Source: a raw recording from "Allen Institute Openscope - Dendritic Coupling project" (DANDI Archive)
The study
Awake, head-fixed mice, free to run on a wheel, are habituated to Gabor-patch sequences and natural movies whose patterns are violated in later sessions. The collection was made to test whether coupling between apical dendrites and cell bodies depends on how well visual input matches predictions.

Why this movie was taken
It is one excerpt of many recordings, not chosen for what it shows. Female mouse 621603 (Rbp4-Cre;Camk2a-tTA;Ai93, 173 days old), anteromedial visual area. Two-photon GCaMP6f in layer 5 pyramidal neurons; brighter means higher calcium. Left: nominal depth 30 µm, aimed at apical dendrites. Right: 310 µm, aimed at cell bodies, recorded simultaneously; a bright cell can ghost at the same spot in the other panel. Gabor sequences run throughout (four 0.3 s images, then 0.3 s blank, every 1.5 s); violating sequences at 7.8-10.5, 28.9-31.6 and 43.9-44.4 s. Mean running speed is 17, 3 and 1 cm/s in the first three 2.2 s bins, then 0. 160 frames over 44.41 s, about 0.28 s each, every one averaging 3 raw frames (10.7 Hz), so fast events are blurred. Motion-corrected and denoised by the authors; fixed contrast set separately per panel; scale not recorded; may be rotated or mirrored.

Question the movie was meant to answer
Does activity in the dendritic and somatic planes change over time, where, and does it relate between planes or to regular sequences, violations or running?

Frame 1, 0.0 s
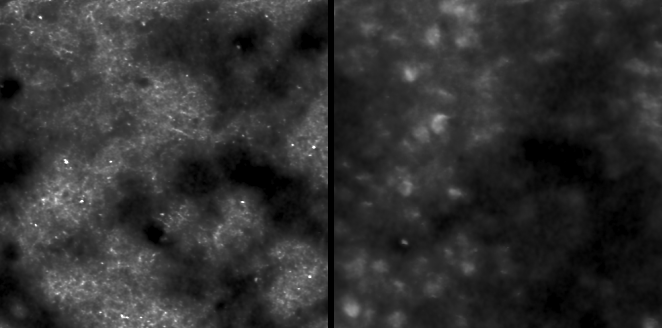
Layer 5 pyramidal neurons span this cortex: their cell bodies lie in the deep plane and their apical tufts branch just beneath the pia. In other work, tufts collect feedback from higher areas while basal dendrites near the soma receive more local and feedforward input. Somatic spikes that back-propagate, together with dendritic calcium spikes, can couple the two compartments. GCaMP6f reports the calcium entering with these events. The experiment asks whether that coupling shifts when a familiar Gabor sequence is violated.

At the start the mouse is running and the sequence is regular. The tuft plane holds a dense mesh of thin processes studded with bright points, probably spines, dendrites seen end-on or possibly axonal boutons. The dark gaps are probably surface vessels and their shadows. Below, a scattered set of somata stands out from diffuse neuropil. Some, including the neighbouring pair in the close-up, have brighter rims or crescents, consistent with an indicator largely kept out of the nucleus. The sparsely lit half of this plane may be shaded by vessels or express less, so its dimness need not mean silence.

One frame cannot separate active cells from those with high expression or resting calcium, and no soma can yet be matched to a tuft branch.

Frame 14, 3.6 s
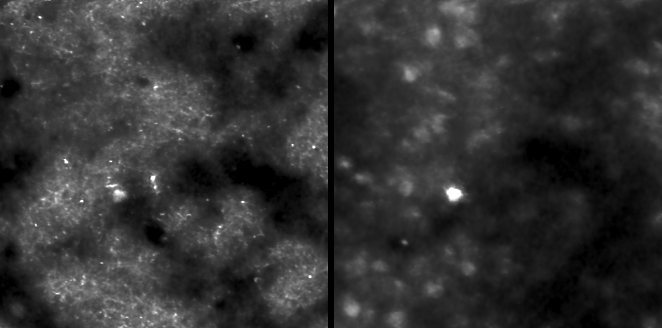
One layer 5 neuron now fires strongly, probably in a burst. Its soma, near the middle of the populated half of the deep plane, sits near baseline until 2.8 s, brightens by 3.1 s and peaks around 3.4-3.6 s. A rise lasting over several frames suggests repeated spikes, since GCaMP6f fades within a few hundred milliseconds of a brief event.

The rounded patch appearing at the same spot in the tuft plane is most likely this soma's ghost. A beaded process a short way off lights alongside it with no bright soma at the matching deep position, so it is a better candidate for real dendritic calcium. It may belong to this neuron's tuft, but timing alone cannot prove it.

An earlier joint event precedes this burst. Two distant somata flare at 2.2 s and are largely down by 3.1 s, and about a dozen short tuft segments scattered over the plane light with them, most offset from either soma. Parts of one or two tufts, or dendrites sharing an input, could do this. The crescent-rimmed cell of the neighbouring pair fades, so some of its initial brightness was probably activity. The mouse is slowing and the sequence is still regular, so no violation explains either event.

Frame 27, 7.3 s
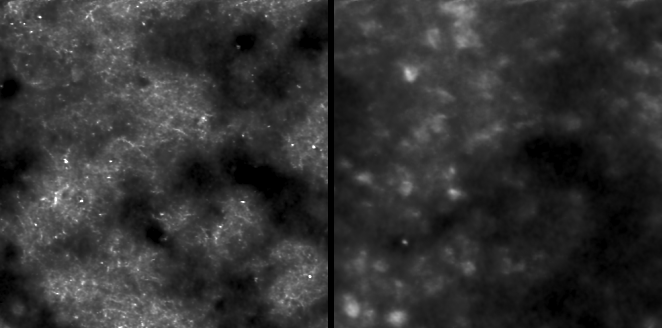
The bursting neuron has stopped firing and is clearing its calcium: its soma fades after 3.6 s and has nearly returned to a modest resting level by about 5.6-6.5 s. The beaded tuft process falls sooner, nearly gone by 4.2 s while the soma is still bright. In V1 layer 5 neurons, calcium signals also decay more slowly in the soma than in the dendrites [PMC6974354], so this fits shared activity without proving a shared cell.

Other neurons fire in turn. At 3.9-4.2 s a soma at the populated margin and a larger, blurrier one in the sparse half flare, then fade by 4.7 s, so that dim half is not silent. A tuft segment lights at 4.2 s with no bright soma at the matching position. A soma in the lower pair rises more slowly and saturates at 5.0 s before declining, suggesting sustained firing. Short tuft segments offset from it light only around its peak, so they may be its dendrites or share its drive.

At 7.3 s several tuft processes, one of them branched, begin to light without a matching soma flare yet. The mouse has nearly stopped, and no violation has begun.

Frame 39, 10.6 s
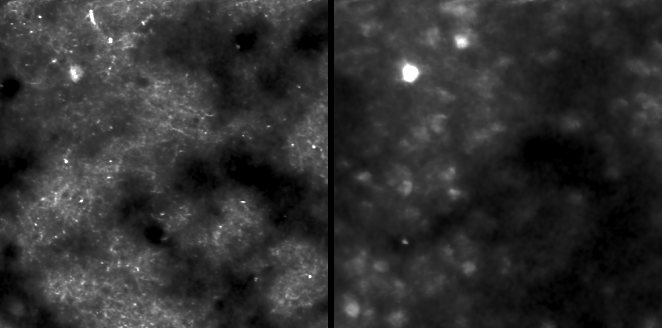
Layer 5 firing is already under way when the first violating sequences (7.8-10.5 s) arrive. Two well-separated somata, one at the populated margin, rise by 7.5 s and peak by 7.8 s. A long curved tuft process, a branched one and several other segments are brightest at 7.5 s and fading at 7.8 s. Because this event starts before the violation, it cannot be a response to it. The processes that began at 7.3 s are now joined by somatic firing, which makes focal movement less likely.

During the violation, about a dozen short segments in one region of the tuft plane light together at 9.2-9.8 s, strongest at 9.5 s, while a few somata brighten modestly. They may belong to a neuron whose soma is weakly lit or outside the plane, or share a local drive. A strong somatic transient peaks at 10.1 s with bright points beside its ghost. A nearby neuron flares intensely by 10.6 s, filling its crescent, as an elongated tuft process and two short segments light with no soma beneath them.

The mouse is still, so running cannot drive this. In a related dataset only the fourth image of a violating sequence is altered [PMC10192216]; if so here, the 9.2 s event follows the first altered image near 8.7 s, but one event cannot show a link.

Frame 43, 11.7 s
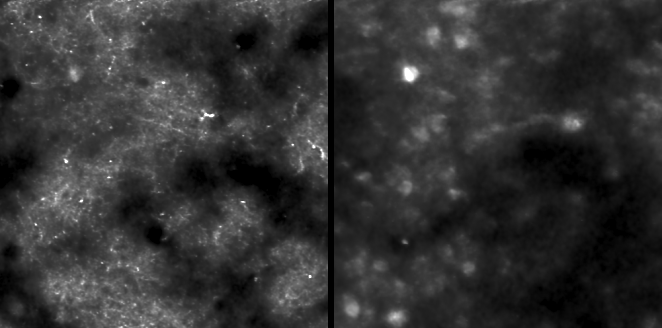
A second layer 5 neuron now takes over, and this one shows more than its soma. In the sparse half, a soma beside the dark gap is near baseline at 10.9 s, brightens by 11.5 s and is still rising at 11.7 s. A long, thin process leading toward it brightens over the same frames, most likely its own dendrite filling with calcium as the cell fires repeatedly. The frame rate is too slow to show which way the signal travels.

From 11.5 s, a short forked tuft segment lights near this soma's position but offset from it, so it is probably not a ghost. More branches light at the tuft plane's edge. These may belong to this neuron, though only their timing suggests it.

The earlier intense neuron decays slowly, while the tuft process that lit with it is dim by 11.2 s, again consistent with faster dendritic clearance. Two other somata flare at 11.7 s. Regular sequences have resumed and the mouse is still, so neither violation nor running is needed for such events.

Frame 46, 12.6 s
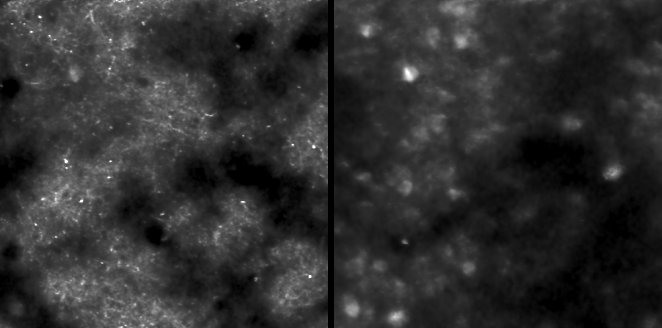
The neuron beside the dark gap has stopped bursting, and its compartments clear calcium at slightly different speeds. At 12.0 s the long process leading to its soma has lost about a third of its rise while the soma keeps about nine-tenths; by 12.3 s the process is nearly back to baseline and the soma is a little under half. That order fits a thin dendrite emptying faster than a cell body, although the difference is barely more than one frame. The forked tuft segment and the branches at the tuft plane's edge stay bright at 12.0 s and collapse by 12.3 s, almost in step with the soma. Their shared time course strengthens the case for one cell or one common drive, without proving either.

Firing then passes to other neurons: a soma in the lower pair flares at 12.0 s, another at the far margin at 12.3 s, and one across the dark gap rises from 12.3 s to bright at 12.6 s. No comparably strong new tuft event accompanies this last cell, so its spikes may not have invaded the tuft strongly, or its branches lie outside the imaged plane. The mouse is still and the sequence regular.

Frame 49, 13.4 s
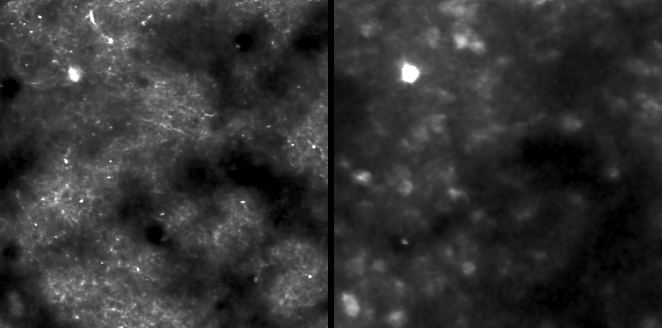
The layer 5 neuron that flared intensely at 10.6 s fires again before its calcium has fully cleared, and the same tuft processes light with it. Its soma still glows through 12.8 s, brightens at 13.1 s and saturates the display broadly by 13.4 s, suggesting several closely spaced spikes. The saturation hides its crescent, so the filled outline need not mean nuclear calcium.

The rounded tuft-plane patch tracks this soma as its ghost. The elongated tuft process seen at 10.6 s rises in step, faintly by 13.1 s and strongly at 13.4 s, along with the same bright spot and short segment as before. None has a comparable soma at its matching deep position, so these are unlikely to be ghosts. A pattern of three offset segments returning with the same soma makes a chance coincidence unlikely: they are probably branches of this neuron's tuft, invaded by its bursts, although dendrites of another cell that always shares its drive remain possible.

The neuron across the dark gap fades between 12.8 and 13.1 s, while a few other somata brighten modestly. Firing thus stays selective during a regular sequence with the mouse still.

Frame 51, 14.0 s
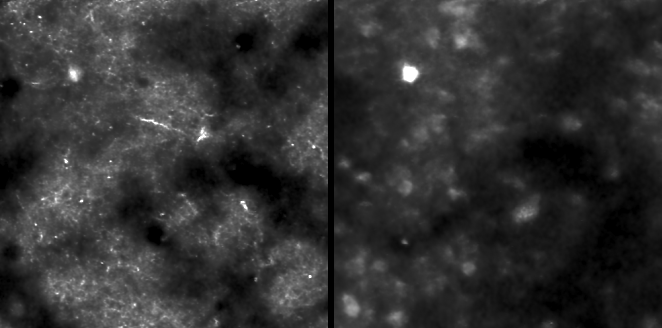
Activity passes to another layer 5 neuron and to other tuft branches while the intense neuron probably winds down. Its soma still saturates the display at 14.0 s, but its ghost in the tuft plane has dimmed, suggesting that somatic calcium is already falling behind the saturation. The nearby elongated tuft process fades by 13.7 s and is nearly gone by 14.0 s, repeating the faster dendritic clearance seen after its 10.6 s event.

In the sparse half, a large, mottled soma below the dark gap emerges at 13.7 s and is brighter at 14.0 s. A long tuft branch and the bright cluster near its end strengthen over the same frames, as does a separate short segment. All are offset from that soma, so they are unlikely to be ghosts. They could be parts of its tuft activated with its spikes, or dendrites of several cells sharing an input; co-timing cannot decide. The sequence is regular and the mouse still, so strong joint tuft and somatic activity again needs neither violation nor running.

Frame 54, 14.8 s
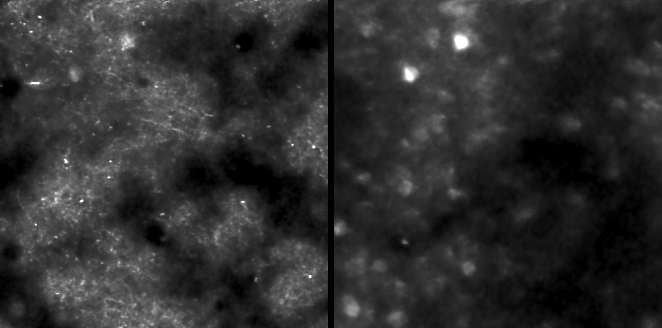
Firing returns to a layer 5 neuron that was active earlier while other bursts wind down. The soma that flared at 10.1 s, close to the intense one, starts to brighten by 14.5 s and saturates by 14.8 s, probably through closely spaced spikes. The patch at its matching tuft-plane position is its likely ghost; a bright point that lit beside that ghost at 10.1 s stays dark, so the two bursts may differ in how strongly they reach the tuft. A second soma at the populated margin rises more modestly.

The mottled neuron has stopped firing: its soma dims at 14.2 s and is near baseline by 14.8 s. The long tuft branch and cluster that lit with it fall somewhat sooner and have mostly dimmed by 14.5 s, keeping shared activity plausible. The intense neuron clears more slowly, and its crescent re-emerges as saturation lifts, supporting cytoplasmic indicator.

Meanwhile a short tuft process near that neuron's ghost brightens from 14.2 s and remains bright at 14.8 s. It rises while the intense soma falls and before the new soma climbs clearly, so it probably reflects local dendritic input or an unseen parent cell. The mouse is still and the sequence regular.

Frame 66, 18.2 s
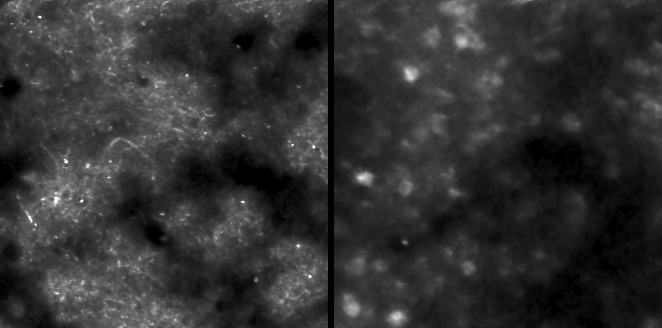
Firing keeps passing between layer 5 neurons, and two cells now repeat earlier bursts together with the same tuft branches. The neuron beside the dark gap flares at 16.2 s, and the forked tuft segment and the beaded branch at the tuft plane's edge light with it, as at 11.7 s; branches and soma are fading by 16.5 s, the branches faster. This return strengthens the case that they are its own tuft. The lower-pair neuron saturates at 17.0 s with short offset tuft segments, some of which lit with its 5.0 s burst; they vanish by 17.6 s while the soma still glows.

The saturated neuron stays bright through 15.4 s, then declines to a modest level by 17.6 s. At 15.4 s two short tuft segments light as two other somata flare; one soma fades by 15.9 s, the other clears by 17.0 s, so the segments cannot be assigned to one cell.

At 18.2 s the margin neuron that fired at 7.5-7.8 s flares, as an elongated tuft process and nearby cluster brighten. The curved tuft process is faintly visible from 17.0 s and clearer at 18.2 s; it also lit with this soma at 7.5 s. The mouse remains still and the sequence regular.

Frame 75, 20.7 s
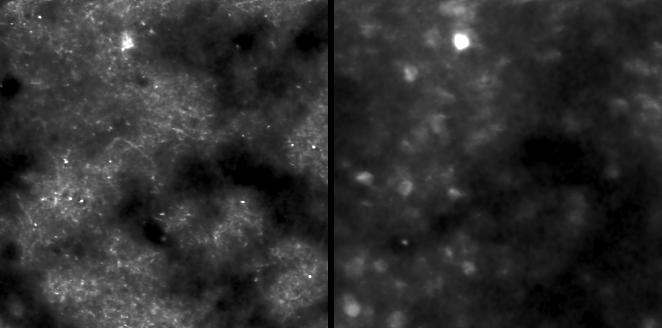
A layer 5 neuron at the populated margin probably fires two bursts, and a curved tuft process follows both. Its soma peaks at 18.4 s, falls by 19.0 s, recovers at 19.6 s and returns to a modest level by 20.7 s. The curved process flares at 18.4 and 19.6 s, dims between, and is faint by 20.1 s while the soma still glows. The same process lit with the same soma at 7.5 s. Three matches make focal drift an unlikely explanation and suggest a branch of this neuron, although a constantly shared input remains possible. The elongated tuft process is bright at 18.4 s but does not return at 19.6 s. A soma in the lower pair also fires at 18.4 but not 19.6 s, so that process may belong to a different cell.

At 19.6 s the large, blurry soma in the sparse half brightens again, with an offset tuft segment that also lit with it at 4.2 s.

From 20.1 s the neuron that saturated at 14.8 s fires again, saturating by 20.4 s. Its tuft-plane patch is largely ghost, but a small bright point beside it, seen with its 10.1 s event, returns weakly. The mouse is still and the sequence regular.

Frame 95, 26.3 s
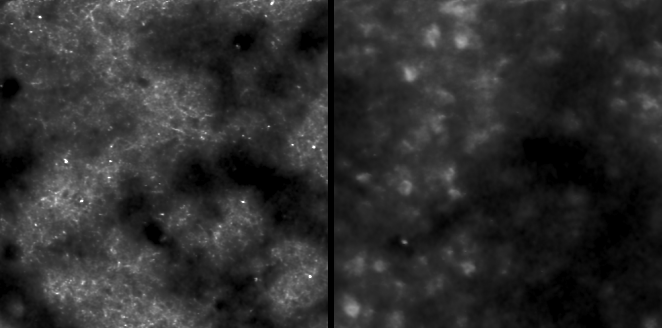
The network settles into a quieter stretch, most clearly in the tuft plane, with one layer 5 neuron clearing a large burst while others fire weakly in turn. The saturated soma has dimmed by 21.5 s, rises slightly again at about 23.7 s and is still modestly bright at 26.3 s. That is slow for GCaMP6f after one brief event, and the second rise shows that further spikes prolonged it. Its rounded tuft-plane patch is faint by 21.5 s, as expected if only the brightest somatic signal ghosts through.

A sparse-half soma flares at 22.1 s. The upper cell of a close pair brightens at 22.6 s, peaks at 23.5 s and falls by 24.3 s. A short, offset tuft segment is bright at 22.6 and 23.5 s and gone by 24.3 s, so the two may be coupled or share an input. At 24.0-24.3 s the forked tuft segment linked to the neuron beside the dark gap lights again, with only a faint rise in that soma, as a margin soma recovers modestly. By contrast, a soma at the far edge of the sparse half flares at 25.4 s without a comparably strong tuft event.

The mouse is still and the sequence regular, so this lull comes without a change in either.

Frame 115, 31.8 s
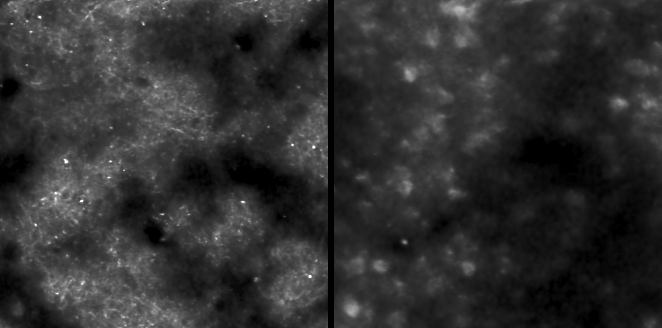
The layer 5 network stays quiet into the second set of violations (28.9-31.6 s), then several neurons fire close together. Before the violations, a thin beaded tuft branch lights at 27.7-27.9 s with no comparably strong soma, and the larger, mottled soma of a pair in the populated half flares at 28.2 s and is largely down by 29.0 s. Its rounder neighbour is modestly brighter at 29.0 s, saturates at 30.4 s and has mostly cleared by 31.6 s. Such staggered firing suggests that adjacent cells are driven separately.

At 30.4-30.7 s a soma at the far edge of the sparse half fires too, and two smaller sparse-half signals flicker. A short, well-separated tuft segment lights in the same frames and is gone by 31.0 s, so the tuft plane is not silent, though it is much less active than in the first 20 s.

This cluster could be a violation response: if only the fourth image of each sequence is altered, as in a related dataset [PMC10192216], it follows the first altered image by roughly half a second. One cluster, involving few cells and within the range seen during regular sequences, cannot show it. The mouse remains still.

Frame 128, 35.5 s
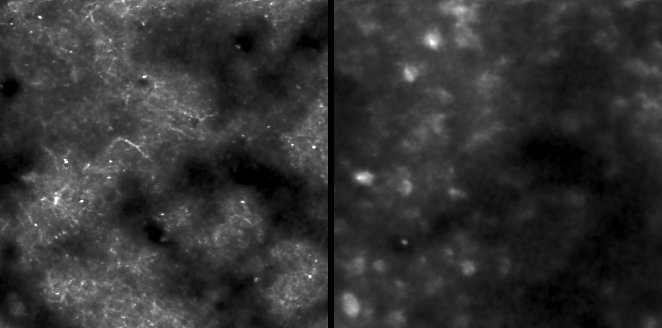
The quiet layer 5 network fires two separate bouts after the violations end. In the first, a neuron at the edge of the field probably bursts: its soma saturates by 32.1-32.4 s, fades through 33.0-33.5 s and is near baseline by 34.4 s. The patch at its matching tuft position is mostly ghost, but a short, well-separated tuft segment is bright at 32.1-32.4 s and largely gone by 33.0 s, fitting fast dendritic clearance or a brief shared input.

After a pause through 34.9 s, two widely spaced somata flare together at 35.5 s and a third, larger one brightens. One of them is the margin neuron active at 7.5, 18.4 and 19.6 s, and the curved tuft process and the branching cluster that accompanied it then light with it again. A fourth joint event after a gap of about 16 s makes chance unlikely; these are probably branches of that neuron's tuft, although dendrites sharing its drive would look the same. The larger soma also fired at 18.4 s, so some of the fainter branches may be its own.

This second bout comes during regular sequences with the mouse still, so it needs no violation or running; the first could be a delayed violation response, but one event cannot show it.

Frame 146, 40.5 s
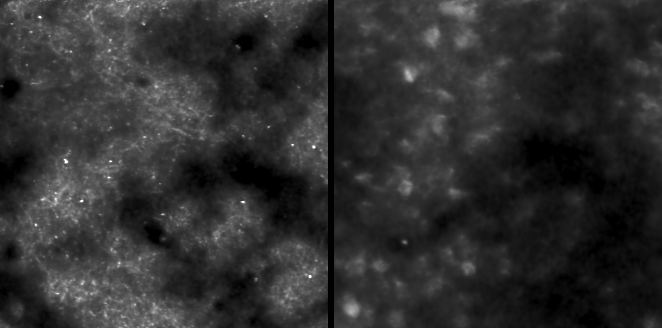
The layer 5 neurons fire again separately, and a familiar soma-tuft pairing returns. The margin soma and its curved tuft process are brightest at 35.8 s; by 36.3 s the upper soma has faded and the process has nearly gone while the margin soma is still bright. The intense neuron of 10.6 and 13.4 s, just below the upper one, flares at 36.3 s without its elongated tuft process, dips, then saturates at 36.9-37.1 s and has largely cleared by 38.0 s. The elongated process and its nearby bright points light only with the second rise. This third match makes them probable branches of this neuron, and the contrast with 36.3 s suggests that weaker firing may fail to reach the tuft. Its rounded patch is a ghost.

The margin soma rebrightens at 37.7-38.0 s, less than in its four strong bursts, and the curved process barely responds. That fits a burst too weak to invade the tuft, so it does not argue against the pairing. The upper soma fires at 39.7-39.9 s; tuft branches brighten then but partly overlap its ghost position, so they are ambiguous.

By 40.5 s activity is low again. The mouse is still and the sequence regular throughout.

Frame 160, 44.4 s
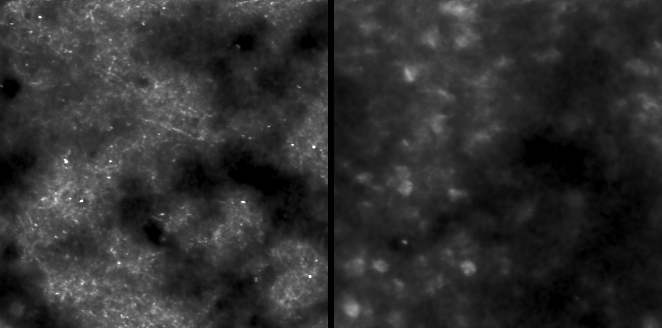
The pair of layer 5 neurons seen at 28-30 s fires in sequence again, showing that adjacent cells are driven separately. The larger, mottled soma flares at 41.6-41.9 s and has mostly faded by 42.5 s, just as its rounder neighbour saturates. The neighbour stays bright at 43.0 s and clears by 44.4 s, suggesting a burst. The soma at the far edge of the sparse half fires with it at 42.5 s, as at 30.4-30.7 s, so these distant cells may share a drive. A streaky tuft process lights with the round cell; part overlaps its ghost position, but a separate, offset segment is more likely dendritic and dims by 43.0 s.

Then the mottled sparse-half neuron of 14.0 s fires at 43.3-43.6 s, and the same long tuft branch, end cluster and separate short segment light with it. That return makes them probable parts of its tuft, or dendrites tightly bound to its drive. It starts before the final violation (43.9-44.4 s), and by then both compartments are already fading.

No surge follows in either plane, though the recording ends too soon to exclude a delayed response. Across the movie, several somata fire repeatedly with their own tuft branches, without a consistent link to violations or running.

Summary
Layer 5 pyramidal neurons send apical tufts to the cortical surface, where feedback arrives in other work. Somatic spikes and dendritic calcium spikes can link the two compartments, and GCaMP6f reports the calcium that enters. Here, neurons fired sparsely and mostly in turn, with no population-wide surge. One probably burst at 3.1-3.6 s as the mouse slowed. Firing then passed between cells, several of which returned with the same offset tuft branches: a margin neuron (7.5, 18.4, 19.6, 35.8 s), an intense neuron (10.6, 13.4, 37.1 s), a neuron beside the dark gap (11.7, 16.2 s), a large blurry one (4.2, 19.6 s) and a mottled one (14.0, 43.6 s). Some tuft events lacked a strong somatic partner (9.5, 27.9 s), and some somatic flares lacked a strong tuft event (12.6, 25.4 s). Activity fell after about 22 s, most clearly in the tuft plane, and recovered only partly, with bouts at 30.4, 32.4, 35.5-37.1 and 41.6-43.6 s.

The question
Largely, for the relation between planes. Activity clearly changes in both, in scattered somata and short tuft segments, and distinct tuft patterns recur with particular somata at offset positions that ghosting cannot easily explain. This is good evidence for stable soma-tuft pairs, as expected if each tuft follows its own soma; in V1 layer 5 neurons nearly all tuft events had a somatic partner, while about 40% of somatic events faded before the distal tuft [PMC6974354]. No branch can be traced to its soma here, so a constantly shared input is not excluded. Violations brought no consistent change. The strong event at 7.5 s began before the first set; a tuft event at 9.2-9.8 s and a cluster of somata at 30.4 s fell within violations, but each occurred once. The last violation is too close to the end to judge. Bursts continued at rest, so they do not need running, but the short running period cannot exclude an effect.

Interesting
1. Repeated pairing is the clearest result. The margin neuron's curved process lit in all four of its strongest bursts and hardly in a weaker one (37.7 s); the intense neuron's process missed its first rise at 36.3 s and lit at 37.1 s. Stronger firing may be needed to invade the tuft. But another neuron saturated at 14.8 s without the tuft point seen at 10.1 s, so burst strength may not be the whole story. Confidence in the pairing is high, in the threshold low to moderate. Test: trace tufts to their somata and record spikes during imaging.

2. Thin processes often clear calcium before somata. Tuft branches of the mottled neuron halved in about 0.3 s against 0.5 s for its soma (14.0 s), but the forked segment at 11.7 s was nearly in step with its soma. Higher surface-to-volume ratio or briefer calcium entry could explain the difference. Confidence is moderate, since frames are 0.28 s apart and bright somata saturate. Test: fast imaging of one sparsely labelled cell during evoked spikes.

3. Active area after about 22 s averages roughly a third of its earlier value in the tuft plane and 40% in the somatic plane, with little change in background, so bleaching is unlikely. Falling arousal, a slight focal change or chance could explain it. Confidence in the decline is moderate, in its cause low. Test: count transients across sessions against pupil size.

